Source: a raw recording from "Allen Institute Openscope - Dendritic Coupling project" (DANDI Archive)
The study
Awake, head-fixed mice, free to run on a wheel, watch Gabor-patch sequences or natural movies whose learned patterns are violated in later sessions. Two depths of visual cortex are imaged at once to ask whether coupling between apical dendrites and cell bodies depends on how well visual input matches prediction.

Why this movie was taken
It is one excerpt of many sessions, not chosen for its content. Male mouse 660986 (Rbp4-Cre;Camk2a-tTA;Ai93, 92 days old), lateromedial visual area; GCaMP6f in layer 5 pyramidal neurons brightens as calcium rises with activity. Left: nominal depth 18 µm, aimed at apical dendrites. Right: 365 µm, aimed at cell bodies. Bright cells can ghost at the same spot in the other panel. Two-photon, 9.5 Hz, motion-corrected and denoised by the authors, 3 raw frames averaged per frame (about 0.3 s); 160 frames, 0 to 50.17 s. Fixed contrast, set separately per panel, gamma 0.7; scale not recorded. Natural movies: 0.7–9.7 s ('Touch of Evil', reversed then forward), 10.7–19.7 s ('flower', reversed then forward), 20.7–29.8 s ('flower' forward), 30.8–39.8 s ('flower', forward then reversed), 40.8–49.8 s ('Touch of Evil', forward then reversed); blank screen between. Mean running speed 0–3 cm/s per 2.5 s.

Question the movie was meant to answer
Does fluorescence change in either plane, where and when, and is any change related between planes or to movie onset, playback direction or running?

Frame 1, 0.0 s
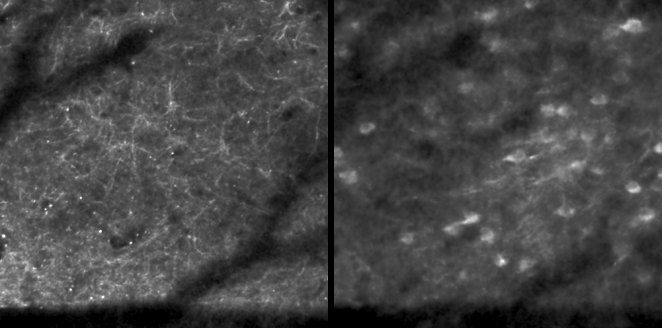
Before the first natural movie begins at 0.7 s, layer 5 pyramidal neurons of this awake mouse's lateromedial visual area are at a baseline that one frame cannot split into indicator abundance and ongoing spiking. In the shallow plane their apical tufts branch through layer 1 as thin, beaded processes, with scattered bright puncta that may be varicosities or dendrites cut end-on. Blood vessels, which lack GCaMP6f, run through as dark bands, and some also shadow the deep plane. There, a scattered set of cell bodies stands out from dim neuropil; several have a darker centre, as expected when the indicator stays out of the nucleus. Parallel streaks beside the central somata are probably apical trunks cut obliquely.

In such neurons generally, basal dendrites receive much of the feedforward drive, while tufts receive feedback that may carry predictions. Spikes can propagate back up the trunk, and tuft calcium spikes can promote bursts, so soma and tuft can be coupled or act separately. The movies, forward and reversed, probe that coupling. Tufts here cannot be assigned to particular somata, and a bright soma's ghost could mimic shared activity, so only changes over time will be informative.

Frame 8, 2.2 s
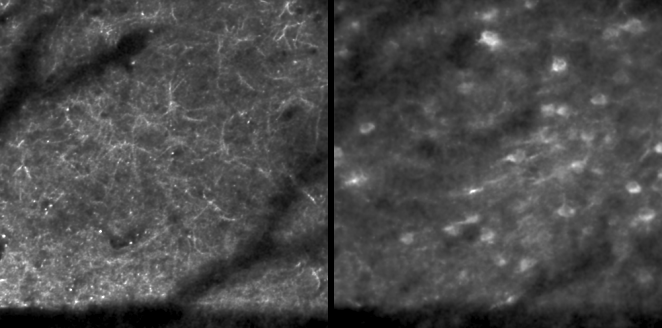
Layer 5 neurons fire sparsely and at different times, and by 2.2 s calcium rises in both planes. The first frame did catch ongoing activity: the brightest soma beside the upper-right edge and a small one low in the deep plane fade within about 0.6 s. A probable trunk segment next to the central soma peaks around 0.6 s, before movie onset, then decays while that soma barely changes; it may belong to another cell.

From about 0.6 s after onset, diffuse neuropil calcium climbs in both planes together, by 2–3% of raw signal at 2.2 s. The climb is gradual, so screen light leaking into the detectors fits poorly; a visual or arousal response of many fine processes is more likely. A cell or process near the deep plane's left edge rises by 1.6–1.9 s. At 2.2 s two upper somata light up within one frame, probably from spike bursts, along with another trunk-like segment, and several separate tuft branches brighten. The leftmost lies near the active deep structure, but its branched shape and later onset argue against a ghost.

Shared input or back-propagating spikes could explain the coincidence. One onset cannot yet tie it to the stimulus.

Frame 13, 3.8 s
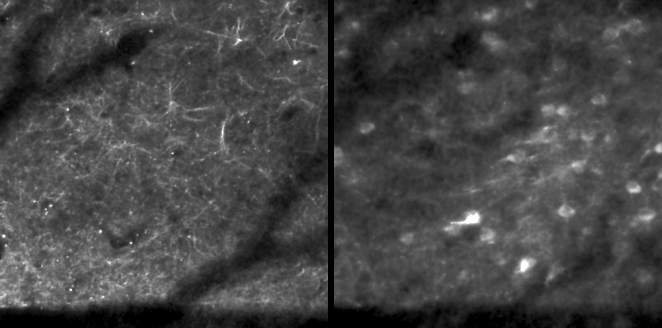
Activity passes to a different small set of layer 5 neurons, still during the reversed clip. Of the two upper somata that fired at 2.2 s, one has lost over half its rise by 2.8 s and the other by 3.2–3.5 s, as expected when calcium is cleared and GCaMP6f unbinds it. A different trunk-like segment, just above the central somata, brightens at 2.8–3.2 s and fades. One lower soma then begins rising at 3.5 s, and at 3.8 s it and a second soma are both very bright, probably from spike bursts. The second lights up together with its attached dendrite, consistent with spikes invading the proximal arbor, although 0.3 s frames cannot show direction. Most other somata barely change, and the diffuse neuropil signal that rose after onset is falling back.

In layer 1 the earlier branches dim, while separate tuft branches in the upper right switch on from 3.2–3.5 s, slightly before the second soma. They have no bright counterpart at the same deep position, so ghosting is unlikely. Oblique trunks could link offset tufts and somata, but independent tuft activity fits equally well. Onset was about 3 s ago, so these somatic bursts are not an onset response; scene content could contribute.

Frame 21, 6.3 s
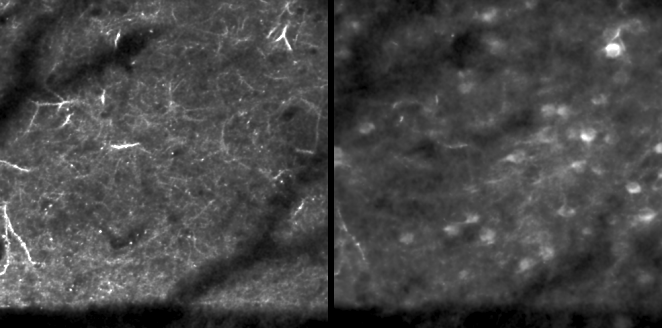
Layer 5 activity shifts from the two lower somata, whose calcium falls steeply between 4.1 and 4.7 s, to a burst in layer 1. The upper-right tuft rises at 5.0 s, peaks at 5.4 s, dims, then brightens again at 6.3 s, when a soma at nearly the same lateral position lights up strongly. Its first rise has no somatic counterpart there, which fits local tuft activity, or a tuft belonging to another cell. Another soma, right of centre, also rises from 6.0 s.

Across the left of layer 1, many branches turn on together from 6.0 s and are much brighter by 6.3 s. Neighbouring branches stay dim, so a focus shift is unlikely; one or a few tufts probably had calcium spikes or received back-propagating spikes. The matching thin lines in the deep plane are shallow-to-deep ghosts, not coupling.

If the clips split evenly, forward playback began near 5.2 s. The left-sided burst follows, but the upper-right tuft had already started, and one switch cannot establish a cause.

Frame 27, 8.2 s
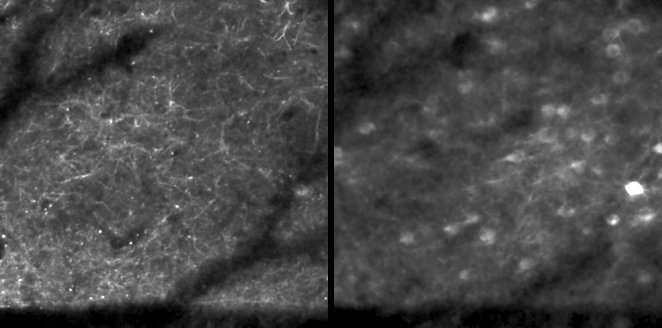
Layer 1 activity collapses while a different soma starts a strong event during the forward clip. The left-sided tuft burst lasts under 1.5 s: branches stay bright to 6.9 s, another branch and a cluster beside the upper vessel join then, and nearly all dim together by 7.6 s. That shared decline fits calcium clearance after brief, probably regenerative dendritic events.

The forked upper-right tuft and the soma just beside its lateral position both stay high to about 6.9 s, then part: the tuft is near baseline by 7.6 s, whereas the soma has lost only about two-fifths of its rise and is still slightly raised at 8.2 s. In single layer 5 cells elsewhere, somatic calcium also decays more slowly than dendritic calcium [PMC6974354], so the lag allows one neuron as well as two. The right-of-centre soma peaks at 6.6 s, and a low soma brightens only around 6.9 s.

The right-hand soma climbs from 7.6 s and saturates the display by 8.2 s, probably through continued spiking; a smaller neighbour below peaks around 7.9 s. The faint shallow patch at the large soma's position is probably its ghost. No bright tuft accompanies it, although its own tuft may lie outside the imaged plane.

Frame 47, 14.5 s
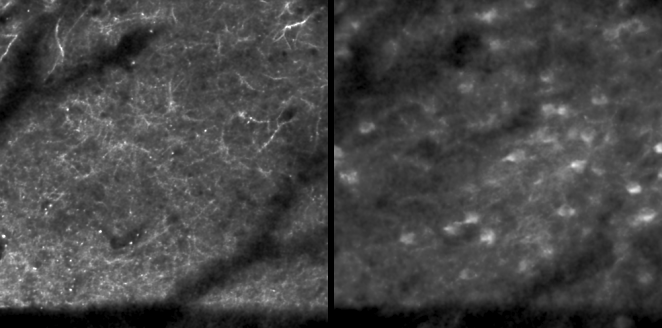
Layer 5 somata mostly quieten while brief calcium events move between sets of layer 1 tuft branches. The saturated right-hand soma fades over about 2–3 s, and its dark, nucleus-like region reappears by 11.4 s, as expected when spiking slows and calcium is cleared. A soma at the right edge is brightest around 9.5–10.1 s, outlasting the end of the clip at 9.7 s. Lower branches, a short central process and a branch beside the right-hand vessel light up at 9.5 s, just before that end, so the blank did not trigger them; they fade by 10.1 s.

During the blank, tufts go quiet and the diffuse neuropil signal sinks in both planes. By 11.4 s, within 0.7 s of reversed 'flower' onset, it jumps again and branches light up across the upper and right parts of layer 1, dimming by 12.3 s. Neuropil and some tufts also rose after the first onset, less abruptly. Feedback, visual drive or arousal could recruit them together.

A soma right of centre peaks at 12.0 s, and short central segments brighten at 12.3 s. At 12.9 s a process above the upper vessel and a short segment to its right light together. By 14.5 s upper-left branches, a branch adjoining the still dim upper-right fork and one beside the right-hand vessel are active. Somata at those positions stay dim, arguing against ghosts and favouring tufts of offset cells or local tuft events.

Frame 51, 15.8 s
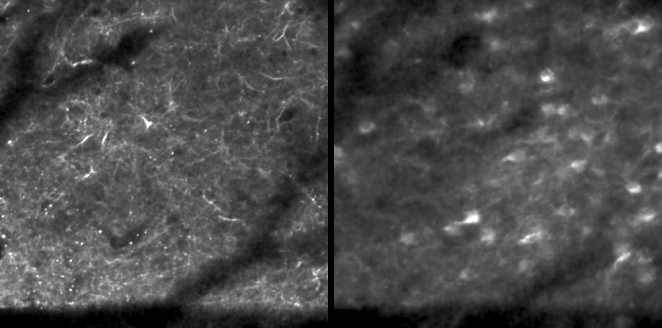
Layer 5 neurons go from near silence to a joint burst in both planes. The layer 1 branches active at 14.5 s fade by 15.1 s, so those tuft events ended quickly. At 15.5 s a spindle-shaped soma with its process beside the lower-right vessel and a patch next to it begin to brighten, together with a branch in lower-central layer 1 and a tuft near the lower right edge. By 15.8 s these are brighter, three other somata have lit up, one with its attached process and one at the upper right edge, a short trunk-like segment joins low in the deep plane, and tuft branches left of centre and beside the upper-left vessel turn on. Diffuse neuropil calcium climbs steeply in both planes over the same frames.

The lower-right tuft lies near the vessel-side soma but differs in shape, so they could be one neuron carrying a calcium event or back-propagating spikes; exact pairing is unproven. The faint deep spot under the bright central branch point is probably its ghost.

If the clip splits evenly, forward playback began near 15.2 s. A burst also followed the previous presumed switch, by nearer 1 s. Changed or unexpected input could recruit both compartments, but scene content, arousal or chance remain possible.

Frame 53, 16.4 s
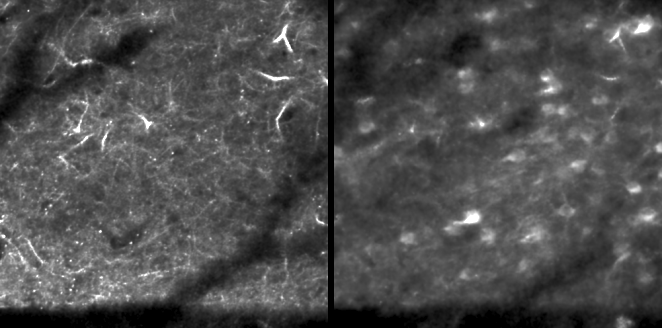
The joint burst spreads in layer 5 neurons, but by switching between groups of branches, while diffuse neuropil calcium peaks in both planes. In the upper right of layer 1, three separate branches, the fork among them, are faint at 15.8 s, light up together by 16.1 s and stay bright. Such sharp, simultaneous onset fits one tuft, or several driven together, having a regenerative calcium event. A soma at the upper right edge, already raised at 15.8 s, strengthens over the same frames. It is not the soma that fired under the fork at 6.3 s, which stays dark now; the fork can thus light without that cell, so the two probably belong to different neurons or couple variably. The edge soma in turn rose one frame earlier than these branches, in step with the left-of-centre and upper-left vessel branches.

The matching thin lines in the deep plane are ghosts. The soma is offset from them and shaped differently, so its rise is probably real.

The lower-central branch and lower-right tuft fade by 16.1 s, and the vessel-side soma dims more slowly, which leaves their pairing unsettled. By 16.4 s lower-left and further left-of-centre branches join, along with two upper somata. Activity thus keeps recruiting new cells about 1 s after the presumed switch, rather than in one synchronous volley.

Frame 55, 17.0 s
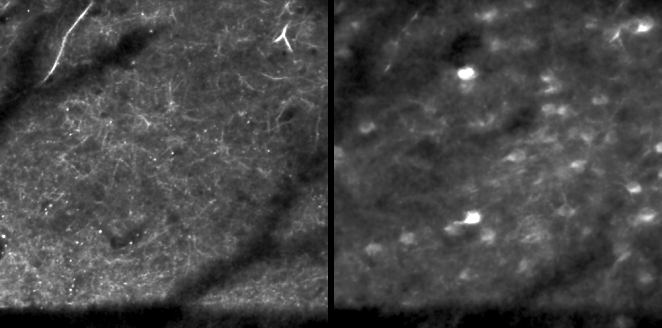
Layer 5 activity contracts in the tufts while one soma starts a separate strong event. The left-of-centre and lower-left layer 1 branches fade through 16.7 s and are near baseline by 17.0 s, so most of those dendritic events were brief. The small deep spots beneath the left-of-centre branches fade with them at matching positions and were probably ghosts.

Of the three upper-right branches that lit up together, two dim while the forked one stays bright. They may be separate tufts, or parts of one with different calcium loads. The nearby soma also dims.

By 16.7 s an upper soma left of centre has brightened to display saturation, probably from a spike burst, while its neighbour below stays dim. At 17.0 s a long, smooth process beside the upper-left vessel lights along its visible length within one frame, probably a dendrite in a regenerative event; its deep match is a ghost. Back-propagation takes milliseconds, so this soma-then-process order does not show coupling. The lower soma stays saturated, hiding any change.

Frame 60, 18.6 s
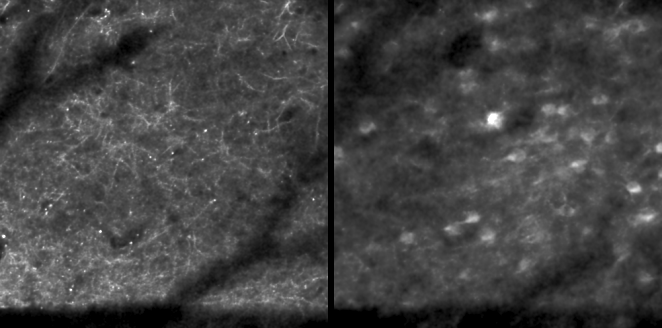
Layer 5 neurons hand activity from the earlier burst to a brief, widespread dendritic event, and one new soma joins it. The upper soma and the long process beside the upper-left vessel both fade after 17.4 s, and the lower soma leaves saturation by 17.7 s, consistent with calcium clearance once spiking slows. A lower-left soma, climbing since 16.4 s, peaks modestly at 17.4–17.7 s.

In layer 1, right-hand branches brighten first, at 17.4–17.7 s. At 18.0 s separate branches on the left, near the centre, at the upper right and beyond the lower-right vessel join within one frame. Their spread suggests several tufts sharing feedback or arousal input, although chance remains possible.

A central soma starts rising in that same frame, saturates the display at 18.3 s and stays bright at 18.6 s, while most branches have dimmed. Thin dendrites generally clear calcium faster than somata, so their different durations do not rule out coupling. The soma's rounded shape and lasting signal argue against a ghost. This comes nearly 3 s after the presumed direction switch, weakening a simple switch response.

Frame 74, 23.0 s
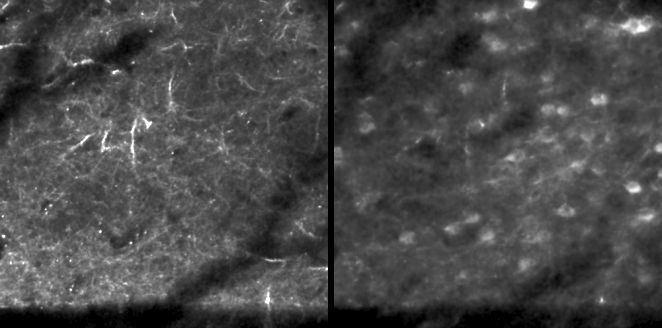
Layer 5 somata fire first, with layer 1 nearly silent, before many tuft branches activate together. The central soma is fading by 19.2 s as a right-of-centre pyramidal soma saturates, probably from a spike burst, with no comparable tuft event. By 20.2 s its dark, nucleus-like centre shows, and by about 21 s it is back near its usual resting level.

Diffuse neuropil calcium sinks during the blank and rises again in both planes within 0.8 s of 'flower' onset at 20.7 s, as after the two earlier onsets, although no tuft branch stands out. Within that rise a low soma brightens from 21.1 s and an upper soma by 21.5 s; they lie where somata fired at 3.8 s and 2.2 s, and both largely fade by 22.4 s. Between 22.4 and 23.0 s branches left of centre, along the upper-left vessel and near the lower-right vessel brighten, as do upper-right somata. Several left-of-centre branches, the vessel branch and the soma at the right edge are the same ones that rose together at 15.8 s, and again do so in one frame. One neuron with an oblique trunk, or cells sharing input, could explain this. The thin deep lines beneath the left-of-centre branches are ghosts, but the upper-right somata are real.

This tuft burst comes about 2 s into forward playback, too late for a prompt onset response. Both occurrences fall in presumed forward 'flower', so scene content is a candidate, as is arousal.

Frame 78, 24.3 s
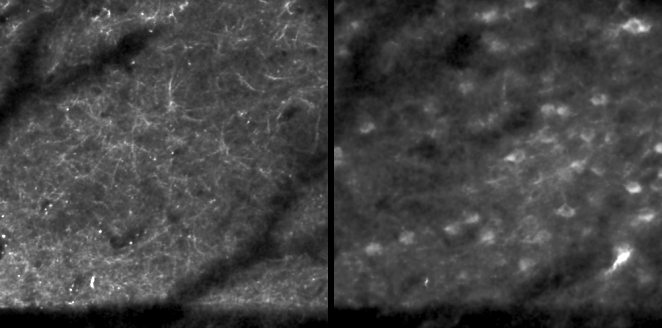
Layer 5 tufts end their shared burst in sequence, and then one neuron fires strongly with no visible tuft partner. Branches beside the lower-right vessel are already dimming at 23.3 s, when an upper-central group in layer 1 reaches its peak. The upper-right somata and the right-of-centre soma brighten in that same frame, so the two planes coincide again, although none can be assigned to those branches. Most of the tufts are near baseline by 24.0 s, while the inner of the two adjoining upper-right somata, with its dark centre visible again, fades more slowly. The thin deep lines under the upper-central branches are ghosts.

A lower-left soma becomes visible at 23.3–23.7 s and stays modestly raised; it lies where one was raised at 16.4–17.7 s, also in presumed forward 'flower'. At 24.0 s the soma by the lower-right vessel, which also rose at 15.5 s, lights up with its attached dendrite and is brighter still at 24.3 s, probably from a spike burst invading the proximal arbor. Layer 1 above it stays dark, so this is no ghost, but its tuft may lie elsewhere. A short lower-left branch and an upper-left cluster are the main new tuft signals. No clip change occurs here.

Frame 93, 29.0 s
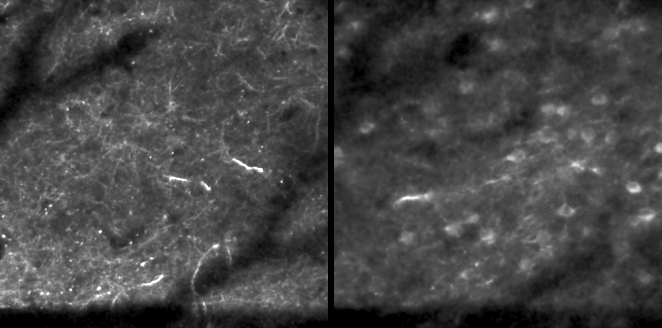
Layer 5 neurons move from near silence through brief somatic bursts to dendrite-dominated events. The soma by the lower-right vessel has largely faded by 25.2 s, and both planes are quiet at 25.9 s. From 26.2 s the right-of-centre pyramidal soma that fired at 19.2 s lights up, saturating with its short apical process at 26.5 s, while upper-right layer 1 branches light and go dark again by 26.8 s. Back-propagation into that neuron's tuft is plausible, but the same soma saturated at 19.2 s with those branches dark, so coupling, if real, is variable. At 27.5 s that soma has largely faded and a neighbour is saturated, with patches lined up along its process that could be other cells or its own dendrite. One frame later, at 27.8 s, long oblique dendrites across lower layer 1 and a branch at the upper right brighten, fading by 28.4 s. They may be that cell's tuft or belong to others; back-propagation would not take a whole frame, but the frames are too slow to order the onsets.

A trunk-like segment deep left of centre lights from 28.4 s with no shallow match, so it is real. At 29.0 s smooth layer 1 segments right of centre, lower branches and a process curving beside the lower-right vessel are bright, probably from regenerative events in several dendrites; the brighter deep patch right of centre is probably mostly a ghost. Forward playback began over 8 s earlier, so no onset or direction switch explains this.

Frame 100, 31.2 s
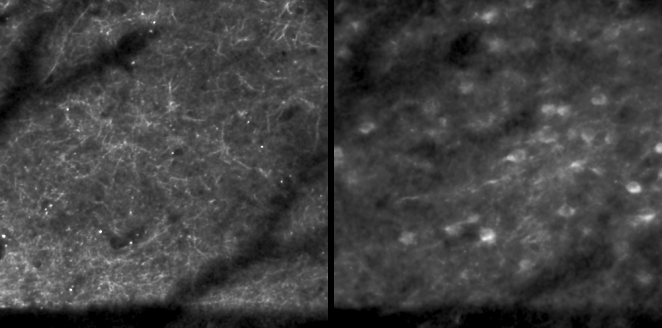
Layer 5 neurons end the dendrite-dominated event in layer 1 while calcium persists in deeper dendrites, then one soma bursts alone. The right-of-centre segments and the process curving around the vessel are near baseline by 29.7 s; a lower-left process lasts slightly longer. In the deep plane, the left-of-centre trunk-like segment brightens further at 29.3 s. A second segment, roughly in line with it, joins and stays strong at 29.7 s after layer 1 dims, so it is no ghost. They could belong to one oblique dendrite or two neighbouring trunks. Back-propagation would be far faster than this lag.

By 30.3 s, in the blank, a low soma and its short proximal processes saturate, probably from a spike burst; it decays through 31.2 s with no visible tuft partner. An offset response is possible, but the burst precedes the 30.8 s onset, which evokes no clear response by 31.2 s.

The deep right-of-centre patch partly persists after its shallow match fades, so it was not purely a ghost.

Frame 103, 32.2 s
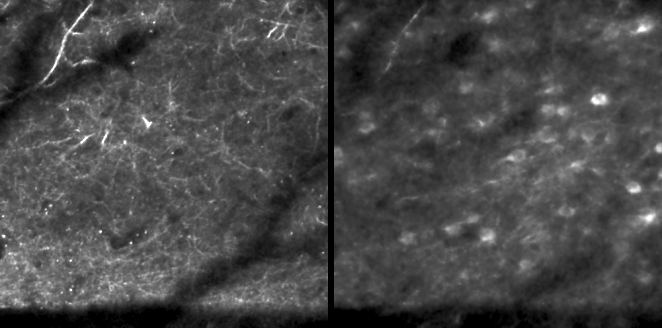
Layer 5 neurons now respond in both planes during presumed forward 'flower', beginning in layer 1 with one small spot and ending in a shared burst. That left-of-centre spot brightens at 31.6 s, and a thin process leading from it joins at 31.9 s, as diffuse neuropil calcium starts climbing in both planes, the fourth such rise after an onset. By 32.2 s the long process beside the upper-left vessel jumps from faint to saturated together with its side branches, probably one dendritic arbor in a regenerative event. Short segments and a branch point left of centre, the branch along that vessel, and a comb-like branch just above the upper-right fork also light up; the fork itself stays dim.

In the deep plane a right-of-centre soma climbs from 31.9 s and two somata near the right edge brighten by 32.2 s, while the low soma keeps decaying. The upper one again rises in the same frame as the left-of-centre segments and vessel branch, as at 15.8 and 23.0 s. Three same-frame recurrences make common ownership or a shared drive likely, without separating them. The thin deep line beneath the long process is a ghost.

All three recurrences fall in presumed forward 'flower'. The long process joined only at 17.0 s and here, about 1.8 and 1.4 s into it. Scene content might drive the group, though its latency varies from 0.6 to 2.3 s.

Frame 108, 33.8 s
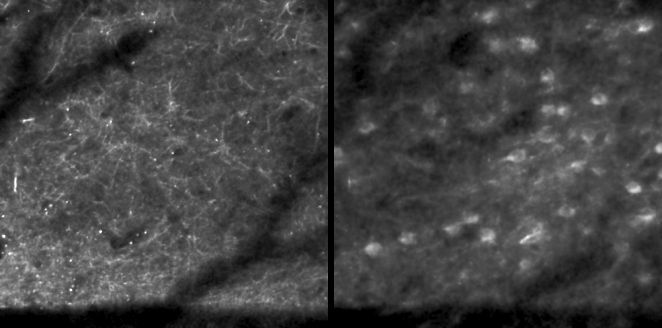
Layer 5 tufts end their shared burst while dendritic activity passes through smaller groups, then somata take over. The comb-like upper-right branch and the right-edge soma both strengthen at 32.5 s; the branch is dim by 33.1 s while the soma fades more slowly. Faster calcium clearance in thin dendrites could explain the lag. At 16.1 s that soma was active with the fork instead, so simple proximity does not identify its tuft. The long process beside the vessel and its side branches dim together from 32.8 s, supporting one arbor.

As they fade, a forked segment below that vessel, a left-of-centre spot and branches beyond the lower-right vessel light up, nearly all gone by 33.4 s. The spot's deep match is a ghost.

A lower-left soma emerges at 33.4 s and is bright at 33.8 s, joined by an upper soma and a lower trunk-like segment without visible tuft partners. Two short segments at layer 1's left edge appear separately. The lower-left soma sits where one rose at 16.4–17.7 and 23.3–24.3 s, so it is probably one cell that has fired 1–3 s into each presumed forward 'flower' passage. Scene content is a plausible drive, though three matches are few.

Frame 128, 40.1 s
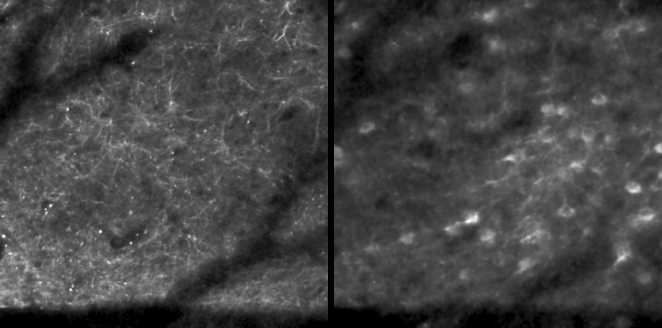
Layer 5 neurons fall back to near silence, then produce separate dendritic and somatic events. By 34.7 s the left-edge layer 1 segments are dark and a process beyond the lower-right vessel is bright. The lower-left soma fades more slowly, and both planes are quiet at 36.0 s. Reversed playback probably began near 35.3 s, yet no burst like the one near 15.5 s occurs and the diffuse neuropil signal keeps sinking for over 0.5 s, so a presumed switch alone does not evoke one.

By 37.2 s a distant low soma is bright and at 37.5 s it saturates with its process, as the upper-right fork also lights up, probably through a regenerative event, peaking at 37.9 s. The fork's deep copy is a ghost, and the soma beneath it that fired at 6.3 s stays dark, which weakens their pairing or shows weak coupling. Both events have largely decayed by 39.1 s.

Between 39.4 and 39.8 s, with the clip still playing, a lower soma and the one beside the lower-right vessel, with its dendrite, light up without bright tuft partners, and both are already dimming at 40.1 s in the blank. They precede the 39.8 s offset, so offset did not start them. Both cells also fired during the 15.8 s burst.

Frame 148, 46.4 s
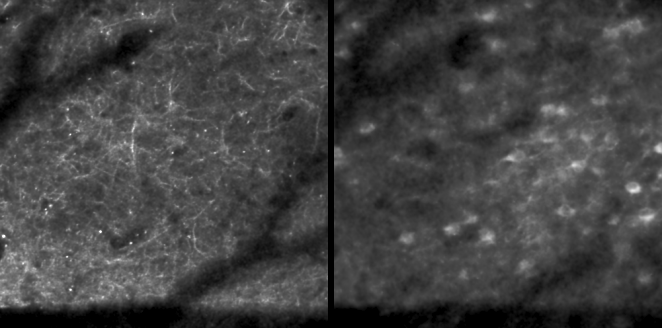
Layer 5 activity again passes between small groups of dendrites and somata, then nearly stops. The lower and vessel-side somata decay by 40.7 s, when a low soma peaks still in the blank, before the 40.8 s onset. Within about 0.5 s of that onset diffuse neuropil calcium rises in both planes, as after all four earlier onsets, and at 41.3 s the central soma is very bright while short upper branches in layer 1 light up. A stimulus-evoked or arousal response fits this repetition.

At 42.0–42.6 s the upper-right fork saturates, probably in a regenerative event, with lower-right tuft branches and a trunk-like segment beside the central soma. The fork's deep copy is a ghost, but the trunk segment has no shallow match. The fork was also active about this far into presumed forward 'Touch of Evil' at 6.3–6.9 s, but it fires at other times too, so chance overlap is possible. The soma beneath it stays dark, further weakening that pairing.

By 43.2 s a neighbouring upper-right set takes over, and at 43.9 s separate central and left-sided segments, with right-hand somata, before quiet at 45.4 s. At 46.4 s, about 1 s after the presumed switch to reversed playback, a left-of-centre process and upper-right somata brighten modestly and neuropil rises slightly. This is far weaker than near 15.5 s.

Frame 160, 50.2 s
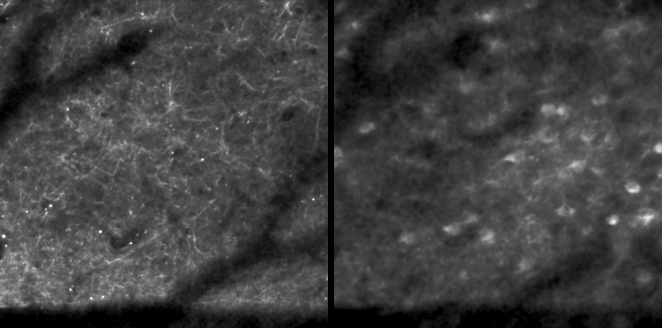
Layer 5 neurons finish with brief dendrite-only events in layer 1, followed by weaker somatic activity. The left-of-centre process and upper-right somata dim by 47.0 s. At 48.3 s a long oblique dendrite, two short segments and a forked dendrite beside the lower-right vessel all saturate, then largely return to baseline by 48.9 s, when a process above the upper vessel and a short segment to its right replace them. Those last two also lit together at 12.9 s, so they probably belong to one tuft or share an input. The thin deep copies are ghosts, and no soma clearly rises with either group. In single layer 5 cells of primary visual cortex, nearly all tuft events also appear at the soma [PMC6974354], so these are more likely tufts whose somata lie outside the deep plane than purely local events, though local ones remain possible.

From 48.9 s a small soma toward the right edge brightens, and by 49.5–49.8 s a larger neighbour joins. This precedes the 49.8 s offset, so offset cannot have started it. Across the excerpt, sparse discrete events occur in both planes without proven tuft-soma ownership, but a small diffuse calcium rise followed all five onsets in both planes. Direction switches had no consistent effect.

